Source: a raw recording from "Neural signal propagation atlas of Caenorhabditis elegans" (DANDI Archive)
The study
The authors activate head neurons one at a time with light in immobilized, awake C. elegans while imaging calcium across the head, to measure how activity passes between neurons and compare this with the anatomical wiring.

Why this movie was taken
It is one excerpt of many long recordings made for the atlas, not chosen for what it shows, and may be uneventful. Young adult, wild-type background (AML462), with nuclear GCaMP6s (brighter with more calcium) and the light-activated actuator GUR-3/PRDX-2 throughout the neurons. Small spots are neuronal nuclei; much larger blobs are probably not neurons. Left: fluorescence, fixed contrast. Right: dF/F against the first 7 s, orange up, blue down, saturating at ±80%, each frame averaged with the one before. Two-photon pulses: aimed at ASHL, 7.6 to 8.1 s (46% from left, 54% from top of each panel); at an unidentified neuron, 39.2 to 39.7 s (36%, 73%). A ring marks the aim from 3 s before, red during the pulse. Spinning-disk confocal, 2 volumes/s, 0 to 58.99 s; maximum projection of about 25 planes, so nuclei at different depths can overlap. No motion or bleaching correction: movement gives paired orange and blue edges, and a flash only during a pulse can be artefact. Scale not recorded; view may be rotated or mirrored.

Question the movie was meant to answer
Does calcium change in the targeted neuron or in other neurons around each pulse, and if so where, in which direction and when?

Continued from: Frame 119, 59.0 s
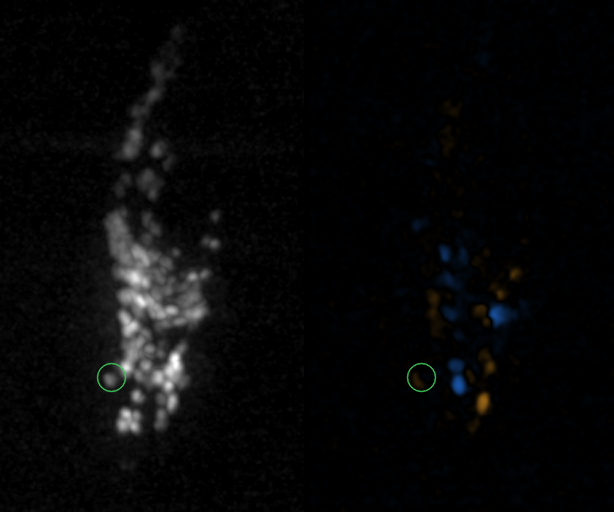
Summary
Worm head neurons carry graded signals through synapses, gap junctions and peptides, and nuclear GCaMP6s follows the resulting calcium with a lag. Before the first pulse the network showed only weak fluctuations. ASHL's calcium rose during its pulse (7.6 to 8.1 s), probably because GUR-3/PRDX-2 depolarized it. An adjoining neuron followed from about 10 s, reaching almost three times its resting signal, and a third from about 10.5 to 12 s; another small nucleus touching ASHL also rose. All of these declined together, from about 16 to 20 s, to roughly half by 23 to 27 s; ASHL was near baseline by 35 s and the partner, with its larger rise, almost there by 42 to 46 s. Far from the target, one neuron at the base of the dim file rose from about 10.5 to 13 s and stayed raised beyond 35 s. Toward the far end, one neuron that had already dipped before the pulse sank to less than half of its signal, joined by a neighbour, and both stayed low. The second target (39.2 to 39.7 s) flashed for one frame, then rose weakly from about 44 to 50 s and again near 55 s. A neuron across the far end became active from about 49 to 50 s.

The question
The movie answers this partly. For the first pulse, ASHL's calcium rises promptly and outlasts the light (8.5 and 9.0 s). Its neighbour rises from 10.0 s and the third nucleus by 12.0 s. These adjoin ASHL, and in other recordings of the dataset targeted neurons themselves often begin their main rise 1 to 3 s after the pulse, so direct slow activation is as plausible as transmission. The distant nucleus at the base of the dim file is the better candidate for a network effect, but this is one trial. The second pulse is not clearly answered: the brightening at 39.5 s was gone from the nucleus by 40.0 s and looks like the light artefact seen in other recordings, while the later rise (44 to 50 s) could be slow activation of the target or spontaneous, and it returned near 55 s. No other neuron clearly followed it. Calcium falls in three cells, but each decline or its acceleration began before a pulse or too gradually to tie it to one.

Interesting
First, ASHL's neighbour responds far more strongly than ASHL, with a two-second delay but a similar decay. It may be driven by ASHL, or be the cell most effectively activated by the light. I am fairly sure of the time course, but not of a connection. NeuroPAL identification, repeated pulses with the aim shifted by a cell, and *unc-13* (synaptic release) or *unc-31* (peptide release) mutants would test it.

Second, the two far-end neurons lose calcium for over 30 s, suggesting a lasting low state. I am fairly sure of the dimming, less of its cause. Unstimulated recordings and a calcium-insensitive red nuclear marker would separate inhibition from spontaneous states, bleaching and movement.

Third, a bright nucleus on the flank opposite ASHL declines from the start, by about 15 to 25% at 15 to 35 s, then faster from about 37 s to roughly half of its signal by 55 s. No neighbouring rise makes up the loss and the head shifts very little, so I favour a real calcium decline over displacement, with moderate confidence. The faster phase seems to begin before the second pulse, so it is probably spontaneous. Tracking the nucleus in 3D with the red marker would test it.

